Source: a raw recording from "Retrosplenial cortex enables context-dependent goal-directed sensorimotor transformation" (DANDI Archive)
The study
Thirsty head-fixed mice learn to lick for water within 1 s of a 3 ms whisker deflection, but only during one of two background noises, which alternate every 20 trials; licking after a 10 ms tone is always rewarded. The authors ask how context changes cortical activity flow from sensation to movement.

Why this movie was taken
It is one of many sessions imaging left dorsal cortex through the cleared skull, with calcium indicators or calcium-insensitive controls. Awake mouse PB178, jRGECO1a (line inferred): brighter means more population calcium, though blood volume also alters brightness; single cells are unresolved. One dF/F panel, -3.2% (black) to +10.5% (white), minus each pixel's 25th percentile; no haemodynamic, motion or bleaching correction. Anterior right, lateral up, midline along the bottom; the top right corner is outside the brain. 200 frames, 0-29.85 s, each averaging 15 raw frames (0.15 s); 27.8 µm pixels. Events: 2.9 s whisker, pink noise (unrewarded), no lick; 13.8 s tone, brown noise (whisker rewarded), lick ~14.1 s, water; 22.3 s whisker, lick ~22.8 s, water. Other movements are unlisted. Approximate atlas positions (x,y %): whisker S1 (36,42), whisker S2 (34,26), auditory (26,18), tongue/jaw M1 (74,52), whisker M1/M2 (70,81), retrosplenial (43,90).

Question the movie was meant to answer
Does cortical brightness change around each stimulus or lick, where and when, and does it differ between trials?

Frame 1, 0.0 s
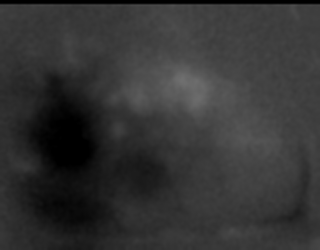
Under the cleared skull lies the mouse's left dorsal cortex, where jRGECO1a reports calcium entering many active neurons at once, in cell bodies and in the surrounding dendrites and axons. From other work, a whisker deflection travels through brainstem and thalamus to whisker S1 and S2 within tens of milliseconds, then reaches whisker motor cortex. Tongue/jaw motor cortex helps drive licking, and a tone enters through auditory cortex. The experiment asks whether noise context changes this flow, so that the same deflection leads to a lick in one context and not in the other. At 0.15 s per frame, the order of the earliest steps will be mostly blurred.

No stimulus has arrived yet, but the cortex is not uniform. Most of it sits near its own low baseline, while lateral somatosensory cortex anterior to whisker S1, probably mouth or forelimb territory, is modestly raised. Posterior cortex behind whisker S1, probably visual, is well below baseline, with a weaker dip in medial parietal or trunk territory. Such patchiness fits the spontaneous, movement- and arousal-linked activity of an awake mouse. However, more blood absorbing light could also darken the posterior patches, and one frame cannot separate the two.

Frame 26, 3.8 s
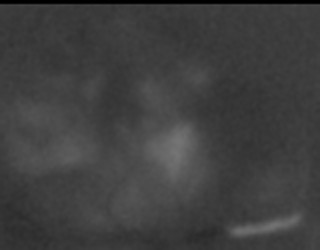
Posterior, probably visual, cortex makes the largest swing here before any stimulus. It is back near baseline by 0.15 s, falls quiet again around 0.6 s and 0.9-1.2 s, recovers briefly, then collapses over a wide area at 1.65 s and rebounds to about 3% above baseline at 1.8-2.1 s, with auditory territory mildly raised too. Reversals this fast and regional are easier to explain by populations falling quiet and then firing together than by blood volume alone, so the earlier caution about blood weakens. A calcium-insensitive control mouse shows mainly changes shared across the field, not regional swings of this size.

The unrewarded deflection at 2.9 s leaves no distinct response in whisker S1 or S2 from 3.0 to 3.5 s. Whisker S1 sinks slightly at 3.15 s, with a faint arc near its anteromedial edge, and a small focus in mouth cortex (tongue/jaw S1) stays within the earlier spontaneous range. In another session of this mouse, two deflections without a lick were each followed by a compact whisker S1 focus within about 0.25 s, so averaging over 0.15 s need not hide a response. By 3.8 s a patch anteromedial to whisker S1, probably limb cortex, is active, perhaps with an unlisted body movement. Tongue/jaw M1 stays near baseline, consistent with no lick. The sharp anteromedial streak is present well before the deflection, so is probably a vessel or brain shift, not whisker-evoked M1/M2 activity.

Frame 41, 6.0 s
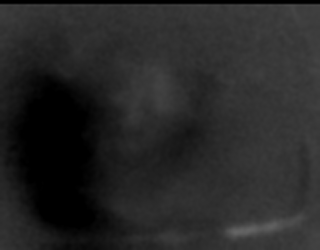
With no listed stimulus or lick, the cortex goes through a large spontaneous swing in which quiet and firing move from region to region. Probable visual cortex at 4.2 s and mouth cortex (tongue/jaw S1) at 4.4-4.5 s are mildly active. By 4.8-5.0 s, calcium has dropped from the anterior edge of whisker S1 through mouth cortex to tongue/jaw M1, which reaches the display floor. At 5.1 s a compact population beside the anterior edge of whisker S1, probably snout or lip territory, flares to about 6% inside this silence and is gone one frame later, while visual cortex rebounds. By 5.4 s probable limb and retrosplenial cortex have joined the visual firing. Posterior cortex then collapses at 5.7 s, nears baseline at 5.85 s and reaches the floor over a wide area at 6.0 s, as the frontal dip largely recovers.

The first posterior collapse, within 0.15 s, is too fast for blood volume alone, and abrupt even for jRGECO1a, whose half-decay was about 390 ms in mouse visual cortex (PMC4846379). Probably neurons stop their ongoing firing together. In other work, visual and retrosplenial cortex of awake mice share spontaneous 5-Hz population oscillations (PMC12894671), which this frame rate could not follow. Such swings dwarf anything seen after the unrewarded deflection, so single-trial responses need caution.

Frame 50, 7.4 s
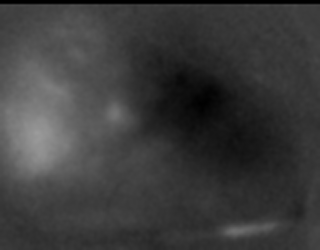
With no listed stimulus or lick, posterior and frontolateral cortex swing separately and, by 7.2 s, in opposite directions. Probable visual cortex recovers at 6.15 s, then falls quiet again at 6.3 s and reaches the display floor at 6.5-6.6 s, so its populations seem to go quiet twice. By 6.9 s the surrounding cortex is active while a quiet core remains, and by 7.4 s activity fills it. This reversal within about 0.3 s points to renewed synchronous firing rather than blood alone.

Somatosensory cortex anterior to whisker S1, briefly active at 6.3 s, is depressed from 6.8 s, and the dip spreads to tongue/jaw M1 by 7.2 s. Low frontal calcium also accompanied visual activity at 5.3 s, but frontal cortex stayed near baseline through the visual dips here, so the alternation is intermittent, perhaps driven by shared arousal or thalamic input. A small focus in whisker S1 at 7.2-7.4 s, about 1.5% above its surroundings and without a listed deflection, could reflect self-generated whisking or purely internal activity. Whisker S1 can therefore light up unprompted.

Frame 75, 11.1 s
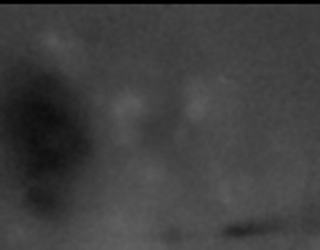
With no listed stimulus or lick, probable limb and trunk cortex, anteromedial to whisker S1, fires in its first strong burst: calcium jumps at 7.7 s, peaks near 4% at 7.8 s and fades over about half a second. It fires again at 9.6-9.9 s, so its activity at 3.8 s need not follow from the deflection. Unlisted movements or shared arousal may drive this.

Visual cortex (probable) keeps cycling between joint firing and quiet, with large swings about every 2 s and briefer flickers on top: it falls from its 7.4 s peak to a deep dip at 8.4-8.6 s, is high again at 9.3-10.1 s, dips at 10.35 s, and collapses once more at 10.95-11.1 s. Frontal cortex stops mirroring it. At 8.6 s mouth cortex is low together with visual cortex, and by 11.1 s frontal areas sit near baseline.

Whisker S1 lights up again at 9.9 s, slightly anteromedial to its earlier focus. Auditory territory rises to nearly 4% at 9.5-9.8 s without a listed tone, which sets a demanding background for judging the coming one. The anteromedial streak has reversed sign, further favouring vessel or brain shift.

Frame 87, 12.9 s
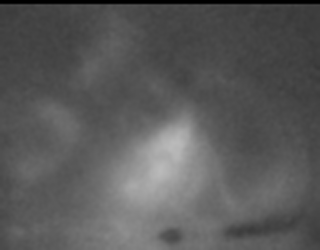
Probable limb and trunk cortex, anteromedial to whisker S1, now fires strongly before any listed stimulus: it sits near baseline through 12.3 s, begins to rise at 12.45 s together with retrosplenial cortex, and is much brighter at 12.9 s. Medial posterior cortex and, more weakly, anteromedial frontal cortex rise with it, while tongue/jaw M1 stays near baseline. An unlisted postural or limb movement is the likeliest cause, through motor output and sensory feedback, though internal arousal could do the same. The background noise must also have changed since 2.9 s, but the time of the switch is unknown, so I cannot link it to this event.

Probable visual cortex keeps cycling: it recovers from the 11.1 s dip by 11.4 s, is mildly active at 11.7-11.85 s, goes quiet again at 12.0-12.3 s, then returns as limb cortex rises. A lateral somatosensory focus flares at 11.4 s and spreads weakly by 11.6 s.

The tone will therefore meet an already active cortex. A faint band between auditory cortex and whisker S2 is also raised, so only a further rise would suggest a tone response.

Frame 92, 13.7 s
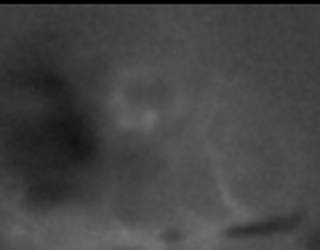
The cortex leaves its joint burst just before the tone. Probable limb and trunk cortex loses much of its calcium by 13.1 s and nears baseline by 13.5 s, consistent with a brief movement or arousal event followed by calcium clearance. Tongue/jaw M1 stays close to baseline.

Probable visual cortex outlasts it: its active patch narrows from a crescent to a compact spot and shifts posteriorly until 13.3 s, persists at 13.5 s, then gives way at 13.7 s to a broad dip, down to about 2% below baseline. This resembles the earlier unprompted collapses. The drop within one frame is abrupt even for jRGECO1a decay, so blood or motion may contribute, although the anteromedial streak barely changes.

Lateral somatosensory cortex anterior to whisker S1 dips at 13.3 s and recovers by 13.7 s. Meanwhile, a weak focus grows at the anterior edge of whisker S1 without a listed deflection, possibly from whisking.

The raised band near auditory cortex has faded, so the tone will meet a quieter auditory background than I expected.

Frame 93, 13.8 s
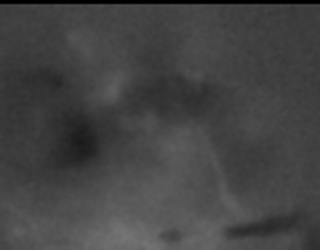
The tone arrives at about this frame, and a faint elongated patch appears over auditory cortex, where the signal was flat and slightly low at 13.7 s. Its place and timing fit the first tone-evoked firing, since sound reaches auditory cortex within tens of milliseconds. However, it is no larger than earlier spontaneous flares, so it needs to grow or persist to count as a response.

A second, brighter focus lies between whisker S1 and S2, with no listed deflection; it could be spread from auditory input, the start of a movement, or ongoing activity. The earlier focus at the anterior edge of whisker S1 has largely faded, so it was a brief event before the tone.

Lateral somatosensory cortex anterior to whisker S1 falls quiet over a wider band, while probable limb and medial cortex rise mildly and visual cortex partly recovers. Tongue/jaw M1 stays near baseline, consistent with the lick still about 0.3 s away.

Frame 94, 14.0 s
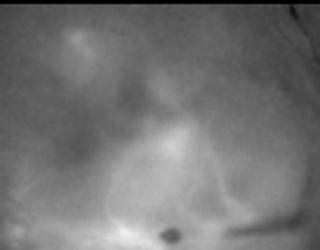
The tone now seems to recruit cortex well beyond auditory areas, just before or as the mouse starts to lick. The auditory patch has brightened in the same place within one frame to about 4%, so it passes the growth test I set. However, the unprompted flare at 9.5-9.8 s was nearly as strong, so timing rather than size supports a sound response. The focus between whisker S1 and S2 has faded, so it was transient.

The larger change is medial: probable limb and trunk cortex jumps from mildly raised to about 6% with a sharp lateral focus, together with retrosplenial cortex and, more weakly, anteromedial frontal cortex. Tongue/jaw M1 rises by about 3%. This pattern probably reflects arousal and whole-body preparation or movement around the lick; 0.15 s sampling cannot order them. A similar medial burst occurred unprompted at 12.9 s, so one trial cannot prove the tone caused it.

The rise is too fast for a typical blood response, but a new dark line at the anterolateral brain edge suggests motion contributes. In a calcium-insensitive control mouse, a tone followed by a lick brought a rise of about 2% over much of posterior and medial cortex well before the lick, so speed alone does not prove firing.

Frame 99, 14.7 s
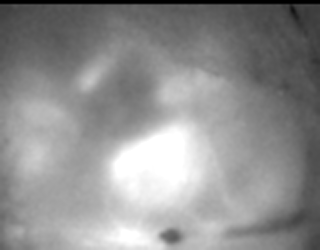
The cortex passes from the tone into licking and drinking. The auditory patch loses its contrast by 14.1 s, but mainly because the surrounding cortex rises: auditory calcium is still about 3.5% there and declines gradually to 14.7 s, so its time course cannot be read as a separate, brief sound response. As the lick begins, mouth cortex (tongue/jaw S1), anterior to whisker S1, lights up and stays raised, plausibly from tongue and lip contact. Tongue/jaw M1 rises to about 5% within a broad frontal increase, so no distinct motor focus stands out. Probable visual cortex jumps above baseline at the same time, too fast for blood alone.

Probable limb and trunk cortex fires in two steps: it peaks at 14.1 s, eases at 14.3 s, then climbs steeply to the display ceiling by 14.7 s. This second, larger surge follows the lick, so body movement or arousal around drinking could explain it better than the tone itself. Yet in another session of this mouse a surge at least as strong began without a listed lick or water, so it is not specific to drinking.

Whisker S1 stays comparatively quiet, raised by about 3% while its neighbours rise more, and a narrow focus grows at the posterior edge of whisker S2 from 14.6 s, perhaps from orofacial movement.

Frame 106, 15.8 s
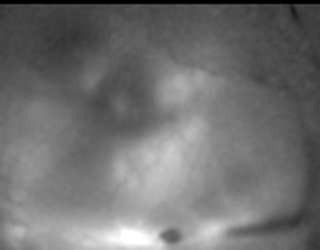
Limb and trunk cortex (probable) eases from its surge, but not as a simple calcium washout. Its activity contracts anterolaterally by 15.0 s, falls by 15.3 s, partly recovers at 15.5 s, and has dropped by about a third by 15.8 s, still well above baseline. The recovery suggests another brief round of firing, perhaps from continued movement. Blood volume typically changes a second or so after such activity and could deepen the decline.

Lateral somatosensory cortex, probably mouth territory, stays active as a compact patch while visual cortex and the S2 focus fade. Continued tongue or lip contact would explain this persistence, though no later licks are listed. Tongue/jaw M1 eases without forming a distinct focus.

Whisker S1 sinks around a small focus that emerges by 15.5 s, near its earlier unprompted flares, perhaps from whisking. Cortex near and behind the auditory area falls low, so no sound response persists. The midline stays bright, where sinus blood or motion may contribute.

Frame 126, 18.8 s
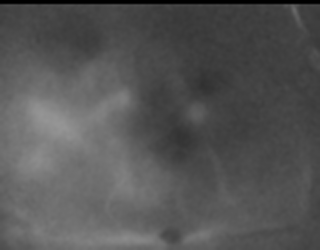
Probable limb and trunk cortex fires again: it strengthens into a compact patch at 16.05 s, stays near 8-9% to 16.8 s and raised through 18.3 s, and loses most of its calcium by 18.8 s. Activity lasting about 2 s, far longer than one indicator transient, implies repeated firing, probably from continued body movement after drinking, though none is listed.

Lateral somatosensory cortex, probably mouth territory, fades by 16.8 s, as expected if licking ended. Tongue/jaw M1 sinks with the frontal cortex. This slower dimming could include delayed blood volume, and a branching vessel stands out there from about 16.5 s, so blood or motion contributes.

Activity meanwhile spreads posteriorly without a listed stimulus. Cortex from the auditory area to S2 flares at 16.2 s and again at 17.0 s; whisker S1, quiet through 16.8 s, recovers from its posterior side and is broadly raised by 18.3 s, together with visual cortex, which peaks near 8% at 18.0 s. Whisking could explain this, as could arousal. By 18.8 s this posterior activity has roughly halved but is still broad.

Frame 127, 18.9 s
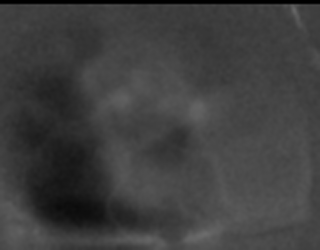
Posterior cortex abruptly falls quiet, ending the spread of activity that followed drinking. Probable visual cortex and its surroundings were still broadly raised at 18.8 s, and one frame later they lie well below baseline. The deepest dip is posteromedial, with a narrower arm running forward toward retrosplenial cortex.

Whisker S1 largely escapes, falling only toward baseline and keeping a weak focus, so the quiet region stops near its posterior edge. Such a regional limit, with midline vessels little changed, argues against a whole-brain shift. Probably visual and neighbouring medial populations stopped firing together, as in the earlier unprompted collapses (for example at 13.7 s). Yet visual cortex loses about 5% in 0.15 s, whereas jRGECO1a in mouse visual cortex took about 390 ms to lose half its signal (PMC4846379). This is abrupt for indicator decay and too fast for blood volume alone, so its size remains partly unexplained.

Frontal cortex, including tongue/jaw M1, recovers slightly toward baseline, and a low patch persists in probable limb cortex.

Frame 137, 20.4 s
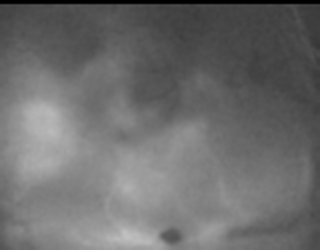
Visual cortex (probable) and then much of the medial cortex switch from quiet to joint firing, with no listed stimulus or lick. Quiet first comes in two separate rounds: the posteromedial dip is nearly gone by 19.05 s, with visual cortex near baseline, and then lateral posterior cortex falls to the display floor at 19.2-19.5 s. Whisker S1 drops with this second round. Whisker S1 mostly recovers by 19.6 s, as the visual dip contracts to a core; that core is active by 20.0 s and brighter at 20.1 s, like earlier rebounds.

A lateral somatosensory patch anterior to whisker S1 rises at 19.6 s, before the visual rebound, then weakens.

By 20.4 s, probable limb and trunk, retrosplenial and, more weakly, medial frontal cortex have joined, resembling the 12.9 s burst. Unlisted movement or arousal probably drives this. A darker midline spot and new lines at the brain edge suggest that brain motion adds to the change. Anterior whisker S1 and lateral frontal cortex stay comparatively quiet, and tongue/jaw M1 rises only slightly.

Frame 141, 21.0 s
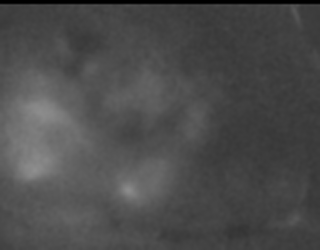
Probable limb and trunk cortex finishes a short burst of firing. Calcium peaks at 20.6 s in a patch that reaches toward the area anteromedial to whisker S1, then declines over about 0.4 s. That pace fits indicator decay once most cells stop firing, unlike the roughly 2 s of repeated activity after drinking. A small posteromedial focus outlasts the rest, probably a local trunk or hindlimb population still firing. The darker midline spot also fades by 21.0 s, as expected if a brief body movement shifted the brain, though arousal alone could drive the burst.

Whisker S1 joins later: a compact focus strengthens at 20.6 s, is clearest at 20.7 s and is gone by 21.0 s, leaving a weak, broader rise anterolaterally and a dip medially. Self-generated whisking could explain this, since no deflection is listed until 22.3 s.

Visual cortex (probable) dims more slowly and unevenly, while frontal cortex, including tongue/jaw M1, settles near baseline.

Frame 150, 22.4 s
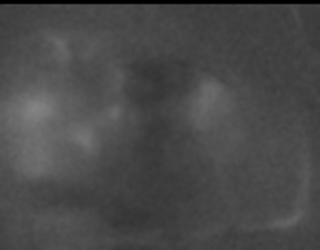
The rewarded whisker deflection arrives just as this interval ends, and the cortex is already changing. At 22.4 s a small focus appears within whisker S1 that was absent at 22.2 s, with a weaker band toward S2. Place and timing fit the first touch-evoked firing, and in another session of this mouse deflections were followed by a focus at almost the same spot. But an equally small focus occupied it unprompted at 21.6 s, so growth or persistence must decide. Whisker M1/M2 shows no focus. Calcium is low at the anterior edge of whisker S1.

Mouth cortex (tongue/jaw S1) swings from a shallow dip at 21.6 s to activity at 22.2-22.4 s. Because this rise is already visible at 22.2 s, it is probably ongoing activity or movement rather than a sensory relay. In a delayed-licking version of such a task, orofacial cortex was instead briefly suppressed after the deflection (PMC8285666).

Probable visual cortex stays active to 21.6 s, quiets mostly by 21.9 s, then fires again before the deflection; a focus posteromedial to whisker S1 also precedes it. Retrosplenial cortex dips sharply at 22.2 s and partly recovers. The trunk or hindlimb focus has faded.

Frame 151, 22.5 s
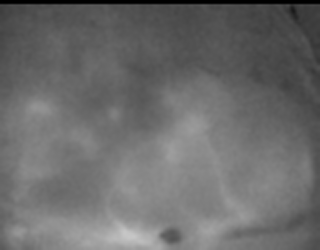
The cortex moves from a small touch-related focus to broad medial and frontal activation about 0.2 s after the rewarded deflection and before the listed lick. Probable limb and trunk, retrosplenial and frontal cortex all rise within one frame, with brighter patches in limb cortex anteromedial to whisker S1. The whisker S1 focus persists in place but does not grow, so a touch response remains plausible but unproven; the band toward S2 blurs into its surroundings.

Whisker M1/M2 and tongue/jaw M1 rise within the general increase, without distinct foci. This could include lick preparation, but the pattern resembles the tone trial at 14.0 s, suggesting shared arousal or movement rather than whisker-specific relay. No comparable rise followed the unrewarded deflection, though similar bursts occurred unprompted.

The dark midline spot and brain-edge lines reappear, so brain motion, probably from body movement, inflates some of the change. Lateral posterior cortex joins little, and the visual focus shrinks.

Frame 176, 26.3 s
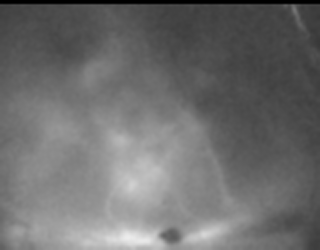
Much of the cortex is already rising before the listed lick, then repeats the sequence of the tone trial. Probable visual cortex climbs above 6% at 22.65 s, and mouth cortex (tongue/jaw S1) rises through 22.8 s to about 6% at 22.95 s. Small foci near auditory cortex brighten at 22.8-23.1 s without a listed tone, perhaps from sounds of licking or water delivery. Tongue/jaw M1 rises only within a broad frontal increase. The early rise fits arousal or preparation for movement; later activity could come from the lick, the reward or body movement, rather than the deflection.

Probable limb and trunk cortex surges twice, touching the display ceiling near 23.7 s, easing to about 6% at 24.8 s and climbing again at 25.2 s, so repeated firing must sustain it. A similar surge in another session of this mouse had no listed lick or water, so drinking need not be its cause. It extends anterolaterally before falling by 26.3 s.

The mouth patch becomes compact and fades after 25.1 s, plausibly as tongue contact ends. The focus near posterior S2 also returns, as after the tone. Whisker S1 loses its small focus, stays low relative to its neighbours and recovers by 26.3 s, so a touch response remains unproven.

Frontal cortex sinks slowly while a vessel there darkens, suggesting delayed blood volume contributes; the brain-edge line reverses, indicating motion.

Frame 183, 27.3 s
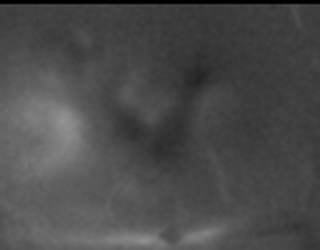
Probable limb and trunk cortex fires once more before going quiet, so its fall at 26.3 s was only a pause. It brightens at 26.6 s, with an arm reaching anterolaterally past whisker S1, then loses more than half its signal between 26.7 and 27.0 s and nears baseline by 27.3 s. That is somewhat faster than indicator decay alone would usually allow, so a brain shift or blood change probably adds to firing that stops together; the brain-edge line weakens too, as expected if a body movement ended.

By 27.3 s calcium is slightly below baseline in a V around the medial and anterior edges of whisker S1, partly overlapping the territory just active. Reduced firing after the burst is likely, and delayed blood volume could deepen it.

Whisker S1 keeps a weak focus inside this quiet rim from 27.0 s, with no listed deflection, while the band near posterior S2 fades. Probable visual cortex stays active as a compact patch with a sharper anterior border, so it does not share the limb shutdown. Tongue/jaw M1 remains low and featureless.

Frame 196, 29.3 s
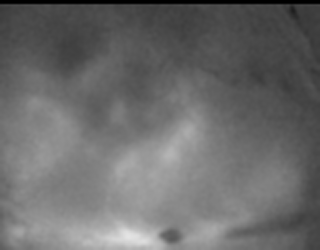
Whisker S1 and the limb and trunk cortex medial to it (probable) fall silent together, then the medial cortex fires again without any listed stimulus or lick. Whisker S1 is mildly active at 27.6 s, but by 27.9 s its core is close to the display floor. The quiet region reaches the edge of visual cortex at 28.2 s and largely recovers by 28.7 s. Because the V-shaped dip eased before this deeper fall, slow blood volume now explains it less well than paused firing.

Some populations stay active through the silence: a lateral somatosensory patch anterior to whisker S1 strengthens until 28.7 s, and compact foci emerge along whisker S1's anterior edge from about 28.3 s, the anteromedial one lasting past 28.7 s. Probable visual cortex dims at 28.2 s, then rebounds.

By 29.3 s probable limb and trunk, retrosplenial and anteromedial frontal cortex are broadly active, tongue/jaw M1 only modestly. The returning midline spot and brain-edge lines suggest a body movement whose brain shift adds to the signal. This closely resembles 22.5 s, so that pattern is not specific to the deflection.

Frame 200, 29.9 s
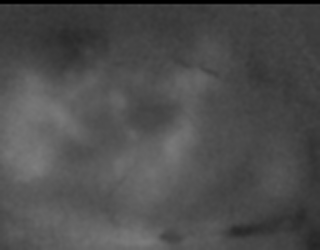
Probable limb and trunk cortex ends its unprompted burst as most of its populations stop firing. Calcium falls from 29.4 s to near baseline at 29.7 s, along with retrosplenial and frontal cortex, before a weak limb rebound at 29.9 s. The brain-edge line and midline spot fade too, so the end of a body movement probably explains part of the drop.

Other areas follow their own course. Probable visual cortex peaks at 29.4 s and dims steadily, remaining active. Lateral somatosensory cortex anterior to whisker S1 peaks around 29.4-29.6 s. Whisker S1 loses its small focus by 29.6 s, and a faint one returns without a listed deflection as a quiet patch forms at its anterior edge. Tongue/jaw M1 settles near baseline.

Across this recording, the two lick trials share broad activation and a long limb and trunk surge absent after the unrewarded deflection. Similar short bursts occur unprompted here, and a long surge without a listed lick or water occurred in another session of this mouse. Three trials therefore cannot separate context from movement, arousal or reward.

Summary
In an awake mouse's dorsal cortex, sensory and motor populations work on top of strong ongoing activity, reported here as population calcium by jRGECO1a. Probable visual cortex cycled between joint firing and quiet, for example low at 0.0, 1.65 and 6.0 s and high at 7.4 s, with large swings about every 2 s early on. Probable limb and trunk cortex also fired unprompted (7.7, 12.9, 20.4-20.6, 29.3 s), often with signs of brain motion.

The unrewarded deflection (2.9 s) left no distinct response. After the tone, auditory cortex brightened at 13.8-14.0 s, but no more than in an unprompted flare at 9.5-9.8 s. Medial and frontal activation came at 14.0 s, just before or as licking began; after the second deflection (22.3 s) it came at 22.5 s, before the listed lick. In both lick trials, mouth cortex rose around the lick and limb and trunk cortex reached the display ceiling (14.7, 23.7 s), staying active on and off for seconds. Repeated firing, probably from movement or arousal, best explains this; drinking may contribute but is not required, since another session of this mouse held a long surge without a listed lick or water. Uncorrected blood volume and motion contribute to some changes.

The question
Partly. Brightness changes clearly around both licks: broad medial and frontal rises (14.0, 22.5 s), then mouth and limb/trunk activity (14.1-18.3, 22.7-26.7 s). A tone response in auditory cortex (13.8-14.0 s) is supported by timing, not by size. The whisker responses are not resolved: from 3.0 to 3.5 s there is no distinct S1 or S2 change, and the S1 focus at 22.4-22.5 s, although it lies where other deflections in this mouse were followed by a focus, resembles the unprompted one at 21.6 s. Tongue/jaw M1 rose only within general increases. The deflection trials differ, since only the rewarded one was followed by broad activation, but noise context, licking and reward changed together. Similar unprompted bursts (12.9, 29.3 s) and single trials prevent attributing the difference to context. In a calcium-insensitive control, about 2% rises also preceded a lick, so part of the broad change may not be calcium.

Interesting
1. Probable visual cortex repeatedly switches between joint firing and quiet, sometimes within one or two frames (1.65-1.8, 6.9-7.4 s), often independently of frontal cortex. This could be a local quiet-wakefulness rhythm; visual and retrosplenial cortex share 5-Hz bouts in other awake mice (PMC12894671). I am confident of the swings, since a calcium-insensitive control lacks regional ones of this size, but not of their cause; some drops outpace the roughly 390 ms half-decay of jRGECO1a (PMC4846379). Simultaneous electrode recordings, faster frames, pupil tracking and haemodynamic correction would test this.

2. Whisker S1 rises much less than its neighbours during drinking, with a small focus inside the quiet zone at 15.8 s. This could reflect reduced whisking or active suppression of touch input, with a few barrels still driven. Another mouse shows a similar quiet zone after its rewarded licks, so confidence is moderate for the pattern, low for the mechanism. Whisker video and deflections delivered during drinking would help.

3. Limb and trunk cortex outlasts the mouth patch after both rewards, firing again at 16.0-18.3 and 26.6 s. Because a long surge also occurs without a listed lick or water, continued posture or limb movement, or arousal, is likelier than reward itself. Confidence is moderate for sustained firing. Body video, unexpected water and calcium-insensitive controls would separate these from artefact.

